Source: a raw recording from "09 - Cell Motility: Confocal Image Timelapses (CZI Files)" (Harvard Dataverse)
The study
The authors filmed live cells carrying a constitutive red reporter in hydrogels (3D culture inferred) to track motility. Conditions are Control, Stiff and CondMed (inferred: untreated, gel stiffening, conditioned medium), each with three gels and three fields per gel, in four sessions. Species, cell type and gel composition are not stated.

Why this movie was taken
It is one recording of that systematic set, not chosen for its content: Control, gel 2, field 1. Two panels show one 639 µm field (10x/0.30 confocal, 1.07 µm/pixel). Left, grey: red reporter, maximum projection of 27 planes (nominal step 5.67 µm), so depth is lost. Right: the same signal in red over brightfield (grey, middle plane only), which the authors used to track gel drift. Nine frames, 1 h apart, span 8 h, labelled hours 37-45 (file clocks suggest about 2 h later); what hour 0 marks is unknown. Drift in xy and focus is uncorrected: motion shared by the whole field is gel or stage drift, and cells may change brightness by entering or leaving the imaged depth. The brightest parts saturate. Brightfield also shows objects outside that depth; large round outlines are unidentified.

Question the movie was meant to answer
Do the cells move or change shape within the control gel over these hours, and how much, once any shared drift is set aside?

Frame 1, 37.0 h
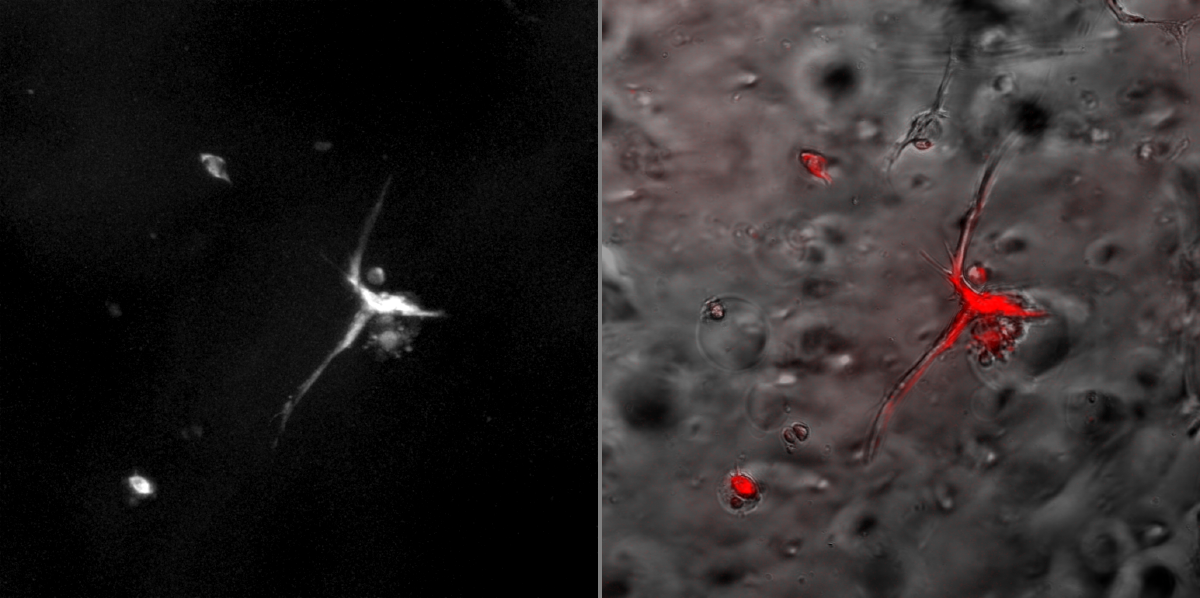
These are living cells embedded in a hydrogel, probably mesenchymal or fibroblast-like judging by the spread one, though the cell type is not stated; human dermal fibroblasts in synthetic gels are likewise multipolar, with organised actomyosin (PMC3857815). In 3D gels generally, such cells extend actin- and microtubule-supported protrusions, grip the matrix through integrins and pull with actomyosin. To advance, they must squeeze through the mesh or degrade it, so a cell can remodel its arms for hours without moving its body. The constitutive red reporter outlines cell shape rather than reporting a signalling state. This untreated gel gives the baseline for how much cells move and reshape over 8 h.

At 37 h one cell is already highly spread: its bright, thick body sends out three main arms, the two longest spanning roughly 300 µm, with finer spikes near the branch point and a fine side branch near the far end of the lower arm. It has therefore already made room in the gel and is probably anchored along several directions. Two other bright cells stay compact: the lower is about 30 µm long and lies in a rounded clear space, the upper about 40 µm including a pointed end. A dimmer, granular cluster touching the spread cell looks like a blebbing or fragmenting neighbour, possibly dying, and an unidentified round body about 18 µm across lies beside the upper arm. Brightfield also shows a slender cell with little reporter, either weakly expressing or outside the imaged depth. Movement cannot yet be judged.

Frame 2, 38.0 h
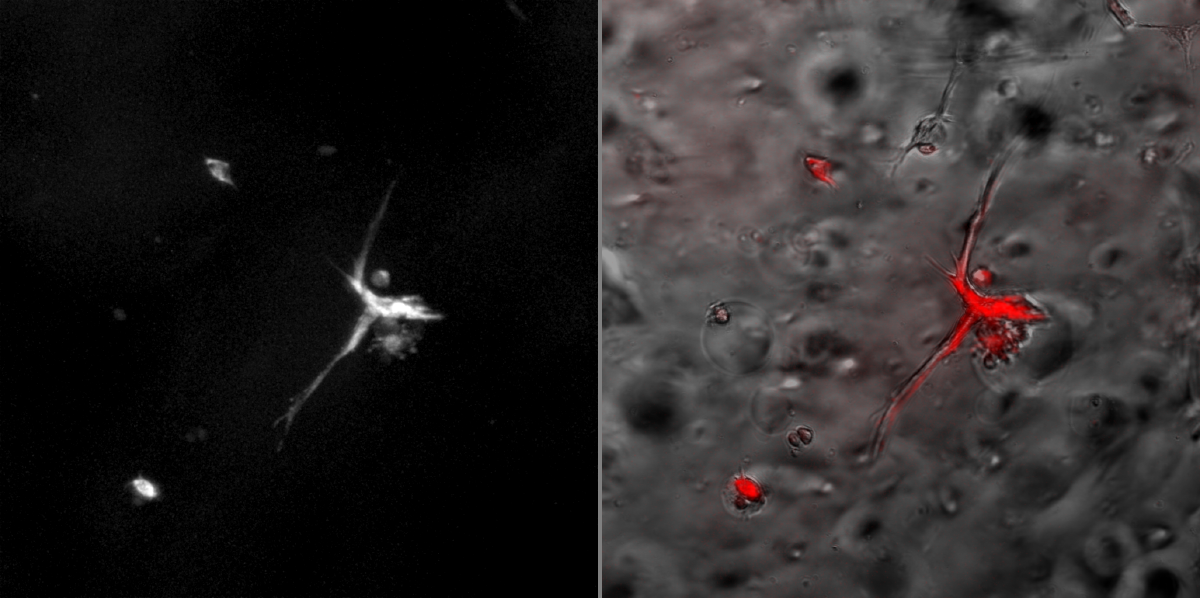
The spread cell is reworking its arms while staying in place. Gel and cells together shift about 6 µm, with the reporter-poor neighbour and background objects moving alike, so this is drift rather than migration. Relative to that drift, the short thick arm beside the dying-looking cluster broadens near its end from a narrow point into a streaky wedge, and its tip probably draws back a few micrometres. The likely cause is local actin-driven spreading at the arm's sides, with some actomyosin retraction at the tip; tilting in depth could also contribute, since the projection flattens the arm. Near the far end of the lower arm, the fine side branch fills with cytoplasm: its reporter about triples and its brightfield outline becomes distinct, so the cell is probably feeding a probing protrusion there. The two long arms and the branch-point spikes keep their layout, consistent with stable anchorage.

The upper compact cell changes little, keeping its area within a few percent and its pointed end. The lower compact cell and the fragmented cluster also change little, so the cluster's fate remains unresolved.

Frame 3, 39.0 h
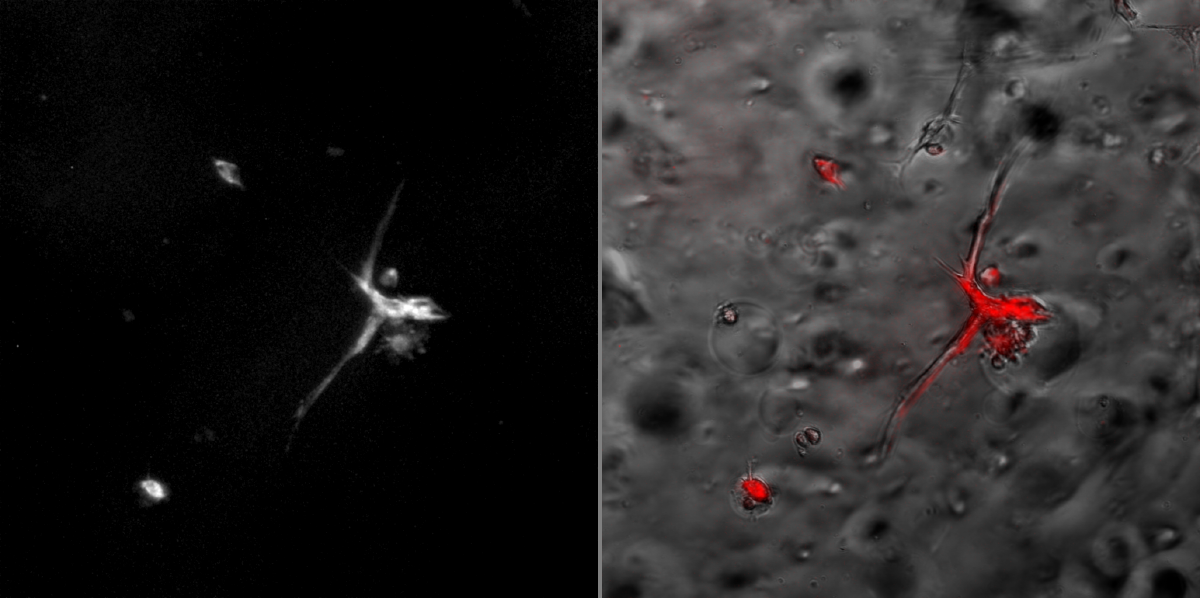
The spread cell withdraws a side branch while keeping its anchorage. At 38 h the far end of the lower arm was forked. Now its side branch, roughly 20 µm long, is reduced to a stub, while the main tip keeps its place once the shared drift of about 8 µm is removed. The brightfield outline of the branch goes too, while the arm beside it stays sharp, so dimming or a depth shift is less likely than real withdrawal. Probably the branch lost its grip and collapsed, as exploratory protrusions often do in 3D gels while better-attached ones persist. The upper arm's tip and the branch-point spikes hold their positions, so the body shows no clear migration.

The short arm stays broad, with a darker gap now separating strands near its end, consistent with continued reshaping there. The lower compact cell's fine spike reaches about 5 µm farther in brightfield, perhaps a filopodium probing the gel, and the upper compact cell barely changes. The granular cluster remains beside the spread cell, its blebs slightly rearranged, with no clear progression toward breakup.

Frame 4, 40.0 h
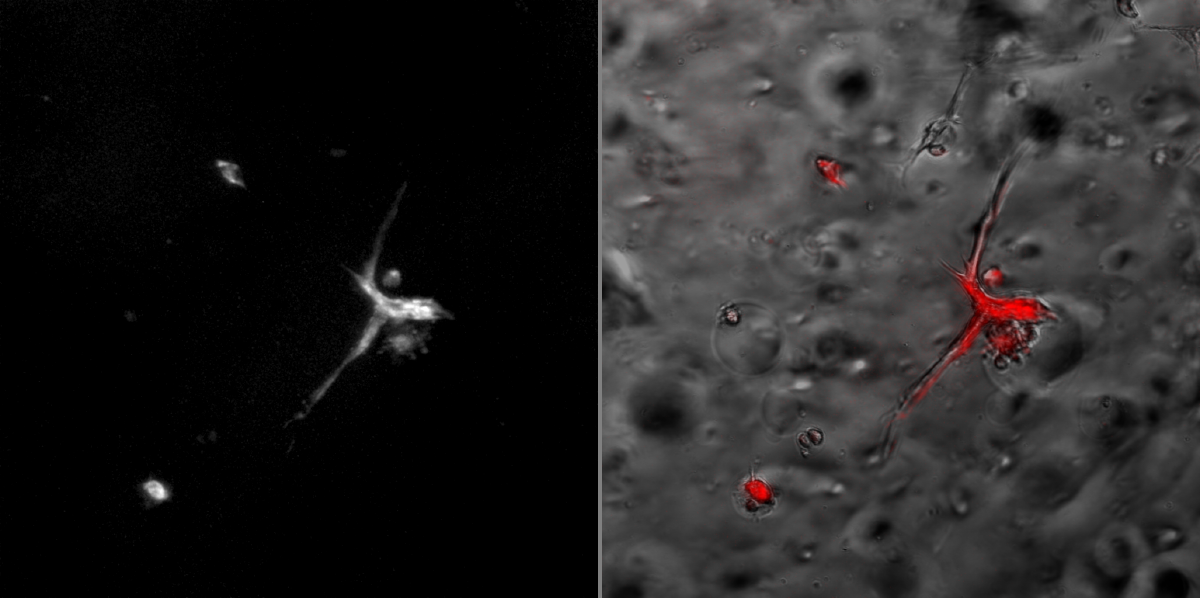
The spread cell re-extends a side process near the far end of its lower arm while the arm's end thins and its body stays put. After removing a shared drift of about 3 µm, the reporter stream near that end narrows to a small knob, and the link to the outermost tip fades, leaving an apparently detached sliver where the tip was. The brightfield outline still runs to about the same endpoint, so cytoplasm may have drained from a thin, still-attached process; however, reporter is dimming in other cells too, which would hide the faintest links first. From the knob a fine side process reaches about 20 µm, on the same line as the branch that had shrunk by 39 h. Brightfield shows it as well, so the cell has probably sent a new probe along the path it had already opened.

The upper arm's tip holds its position, while the longer branch-point spike looks a few micrometres shorter. The short arm's strands draw together, with at most a few micrometres of tip advance. Both compact cells stay in place, and the granular cluster shows no clear progression.

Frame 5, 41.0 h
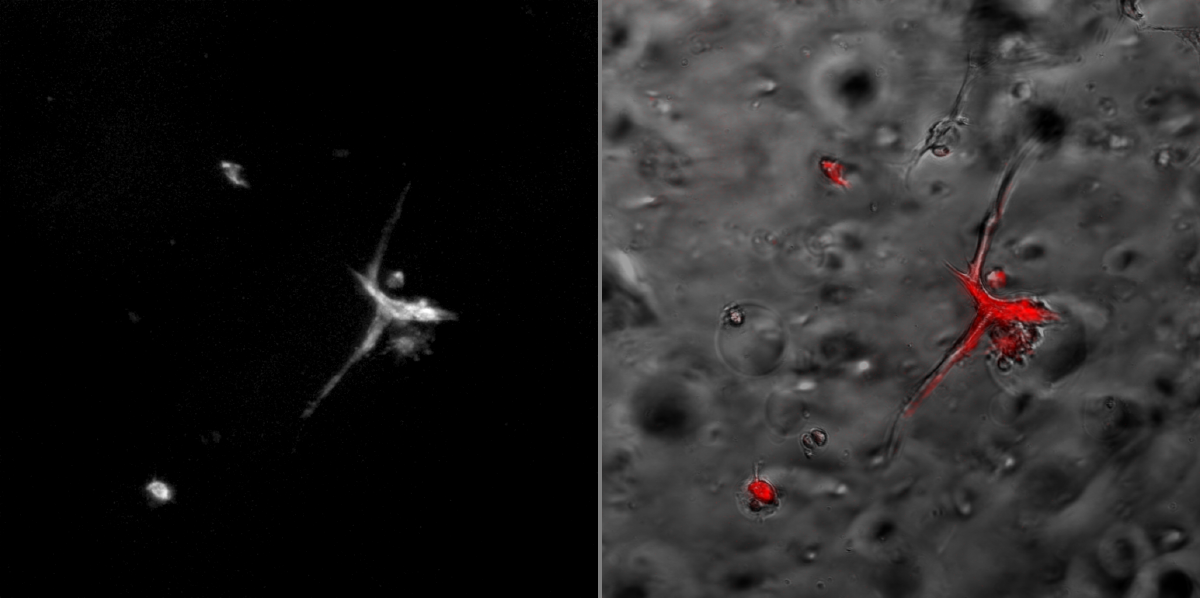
The spread cell keeps its anchorage but withdraws the fine side process that the lower arm showed at 40 h. The knob it came from stays put once a shared drift of about 4 µm is removed, and the process also fades from brightfield, so this looks like a short-lived probe, probably collapsing because it never gripped the gel firmly. The sliver beyond the knob is fainter, yet the brightfield outline still reaches about the same endpoint, so the arm has not retracted as a whole. How much cytoplasm has drained is uncertain: the lower compact cell is also about a fifth dimmer than at 37 h, so part of the fading along both long arms comes from imaging.

The short arm tapers into a more pointed end without a clear tip advance, and the branch-point spikes persist. The upper compact cell slims slightly and keeps its pointed end. The lower compact cell, granular cluster and reporter-poor neighbour show no clear travel. Remodelling remains confined to cell edges and arm ends.

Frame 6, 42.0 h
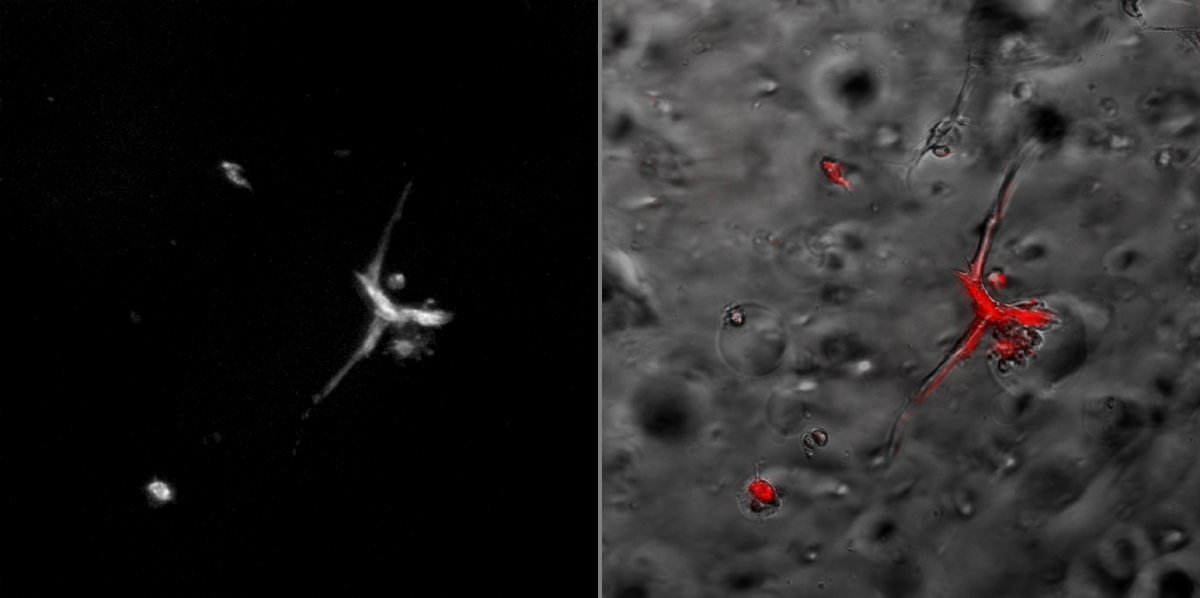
The spread cell is pulling in its edges and starting to shift cytoplasm, while its long-arm framework stays anchored. Shared drift is under 1 µm this hour, so the changes are local. The longer branch-point spike withdraws by roughly 10 µm to a short tapered corner, while the upright spike beside it persists in brightfield; the adjoining body thickens, and reporter at the base of the upper arm rises by more than half relative to the lower compact cell. The short arm's pointed tip also draws back about 5 µm and blunts, while the arm narrows and leaves a small round knob beside its upper edge. Actomyosin contraction after weak adhesions release would probably do this, returning cytoplasm to the body.

The lower arm's continuous reporter now ends about 20 µm nearer the body, in a new knob with a thin, beaded trace beyond. Its brightfield outline still reaches the old endpoint, which supports draining along a retained process. The upper arm's tip holds, so this is not yet body migration. As the short arm narrows, the bright core of the granular cluster beside it shifts about 4 µm away. The upper compact cell is slightly slimmer with its point kept; the lower one stays put.

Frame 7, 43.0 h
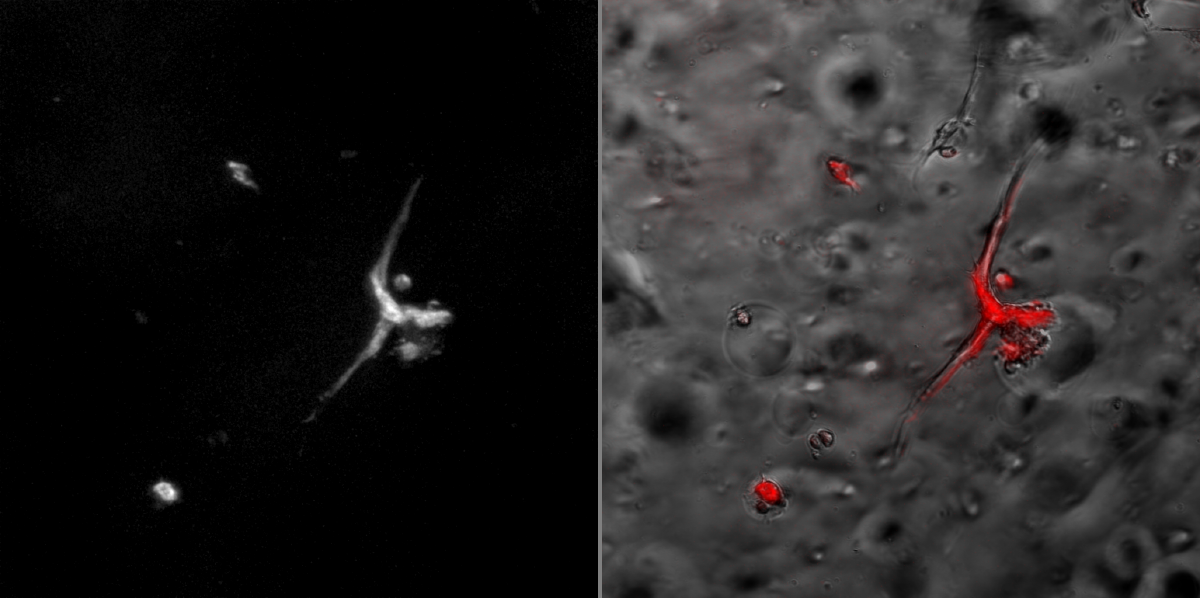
The spread cell moves cytoplasm into its upper arm as its short arm retreats. Relative to the lower compact cell, reporter along the middle of the upper arm has at least doubled since 42 h, far more than the slight brightening elsewhere, and it reaches about 8 µm further out inside an unchanged brightfield outline. Cortical contraction has probably pushed cytoplasm along an arm that was already there. At the branch point the pointed corner pulls in roughly 9 µm against a shared drift of about 7 µm, so the body curves smoothly into the upper arm, although fine barbs remain there in brightfield.

The short arm draws back about another 6 µm and becomes stubbier, with weaker signal where it joins the body. Continued actomyosin retraction after loss of grip would fit. The core of the granular cluster shifts a further 3 µm or so away from this arm and looks rounder and more compact, perhaps displaced by the contracting arm or condensing.

The lower arm's knob holds its place, while a bead just beyond it now carries a sideways process about 10 µm long, suggesting renewed probing near the former side branch. The compact cells do not travel, so the spread cell is reshaping without clear net migration.

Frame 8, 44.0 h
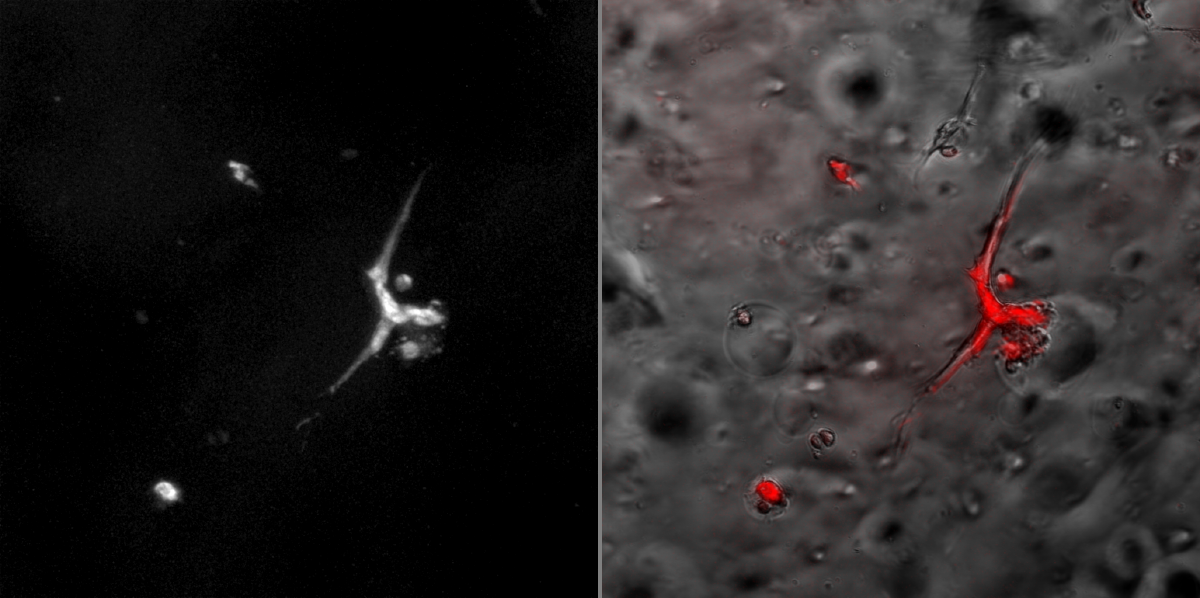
The spread cell pushes a pointed corner back out where the upper arm meets its body and re-extends its lower side process. Shared drift is only about 1 µm, yet the corner's tip moves out roughly 4–5 µm while its flanks pinch in. It forms where a fine barb remained in brightfield at 43 h, so renewed actin protrusion or contraction around a persisting adhesion probably sharpens it. Near the far end of the lower arm, the side process grows from about 10 to 20 µm and is distinct in brightfield, along the same line as at 38 and 40 h, as if the cell keeps probing one opened path.

Cytoplasm also keeps redistributing. The lower arm's continuous reporter ends about 10–15 µm nearer the body, so the side process now looks cut off beyond a gap. The arm's brightfield outline still reaches the old endpoint, so this again looks like draining along a retained process. The short arm's tip draws back several micrometres more. Upper-arm signal rises by about a third to a half more along the middle of the arm, relative to the lower compact cell, and reaches roughly 10 µm farther as a thin taper; its brightfield outline does not advance, so cytoplasm is probably flowing outward within it.

The upper compact cell becomes lumpier, with a dark cleft before its retained point. No cell clearly migrates.

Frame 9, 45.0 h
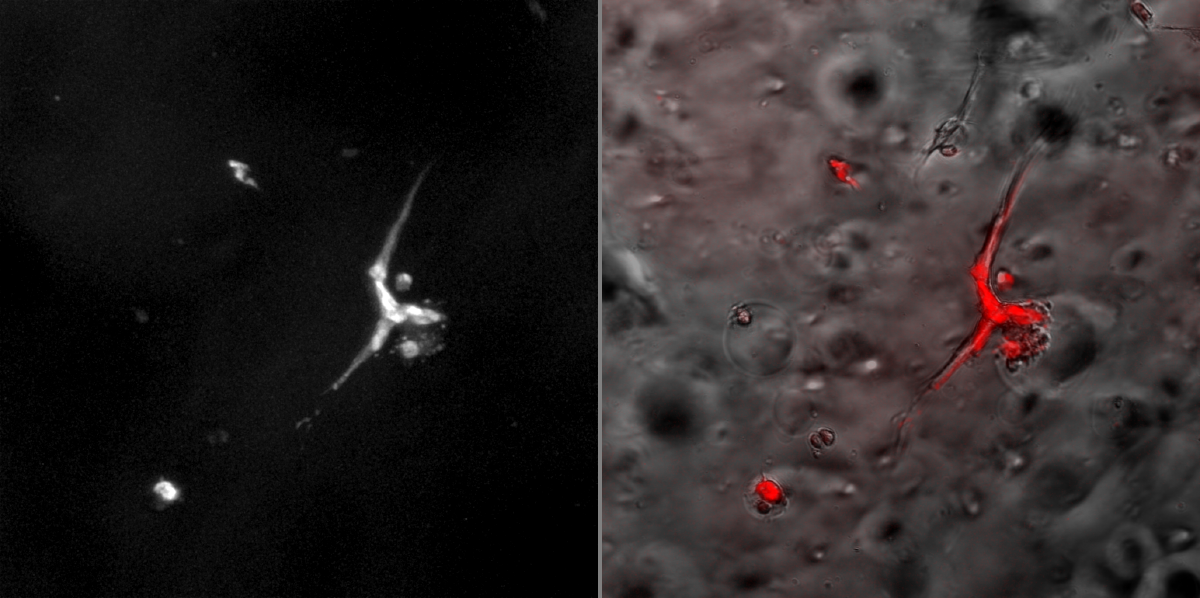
The spread cell blunts the corner it re-extended by 44 h, tightens just below it and keeps filling its upper arm. Shared drift is only about 1 µm, yet the point rounds into a knob, drawing in about 2 µm, with a narrower waist separating it from the body. A short-lived probe, reabsorbed by local actomyosin contraction, would fit. Reporter near the upper arm's tip roughly doubles relative to the lower compact cell, while the arm's brightfield outline stays the same, so cytoplasm is probably still moving outward along it.

The short arm's tip holds, ending its recent retreat, while its blunt end tapers to a point and the small knob on its upper edge fades. The lower arm's continuous signal ends about 3 µm nearer the body, so draining has slowed; beyond the gap its side process keeps its full length in reporter and brightfield.

The compact cells, reporter-poor neighbour and granular cluster do not travel in this hour. Over these 8 h, cells in this field reshape edges and arm ends by several to tens of micrometres, without clear net migration. Persistent anchorage probably limits the spread cell; what holds the compact ones is unknown.

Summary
These gel-embedded cells probably change shape by balancing actin-driven protrusion against actomyosin pull on matrix adhesions, as 3D cells generally do; the reporter shows shape and cytoplasm, not those forces. At 37 h the spread cell has two long arms, a short arm and fine spikes. From 38 to 41 h its short arm broadens, splits into strands and tapers again. A side process on the lower arm fills at 38 h, is gone at 39 h, back at 40 h, gone at 41–42 h, and regrows along the same line from 43 to 45 h. Around 42–43 h the longer branch-point spike and corner withdraw, the short arm begins a clear retreat and the upper arm starts to fill; a corner re-forms at 44 h and blunts by 45 h. By 45 h continuous reporter has withdrawn by roughly 55–60 µm from the lower arm and reaches some 20–30 µm farther along the upper one. Both brightfield outlines keep their endpoints, so cytoplasm has probably shifted within a retained framework. The upper compact cell becomes lumpy in place; the lower one changes little beyond a fine, variable spike.

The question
Cells change shape but show no clear net migration. From 37 to 45 h the compact cells, the reporter-poor neighbour and background objects all shift together by about 28 µm, which is drift. After removing it, the compact cells and the roots of the spread cell's long arms stay within a few micrometres, while its short arm shortens by roughly 25–35 µm, mostly after 41 h, and its edges usually change by 5–10 µm per hour, up to about 20 µm for fine processes. The movie answers partly: lateral shape change is clear in 37, 41, 43 and 45 h, but depth movement is lost in projection, slow migration could be missed in 8 h, and one spread cell cannot represent the control gel. In another control gel over the same hours, one spread cell withdrew its processes and became compact.

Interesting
1. The spread cell moves reporter from its short arm into its upper arm. Relative to the lower compact cell, the short arm loses about half by 45 h and the upper arm more than doubles, nearly all from 42 h on, while the total for the spread cell and attached cluster returns close to its 37 h value. This could be polarisation before body movement. Fairly sure of the redistribution, because the dimming of 39–42 h is shared by other cells and other control gels and is reversed by 45 h, but tilt could contribute; unsure of its meaning. Longer 3D imaging with a nuclear label, with and without myosin inhibition, would test it.

2. The lower arm's outline outlasts much of its reporter, and the side process returns repeatedly to one line. The cell could be holding thin processes or reusing tunnels it has opened in the gel. I cannot tell which. A membrane dye plus fluorescently labelled gel would separate them.

3. The granular cluster, diffuse at 37 h, gains a compact, rounder core that shifts about 6–7 µm away from the short arm between 41 and 43 h, as that arm retreats. It could be a dying neighbour condensing, or debris moved by the spread cell. Low confidence, as focus may differ. Caspase and membrane-integrity dyes, with z-sections, would test death and engulfment.

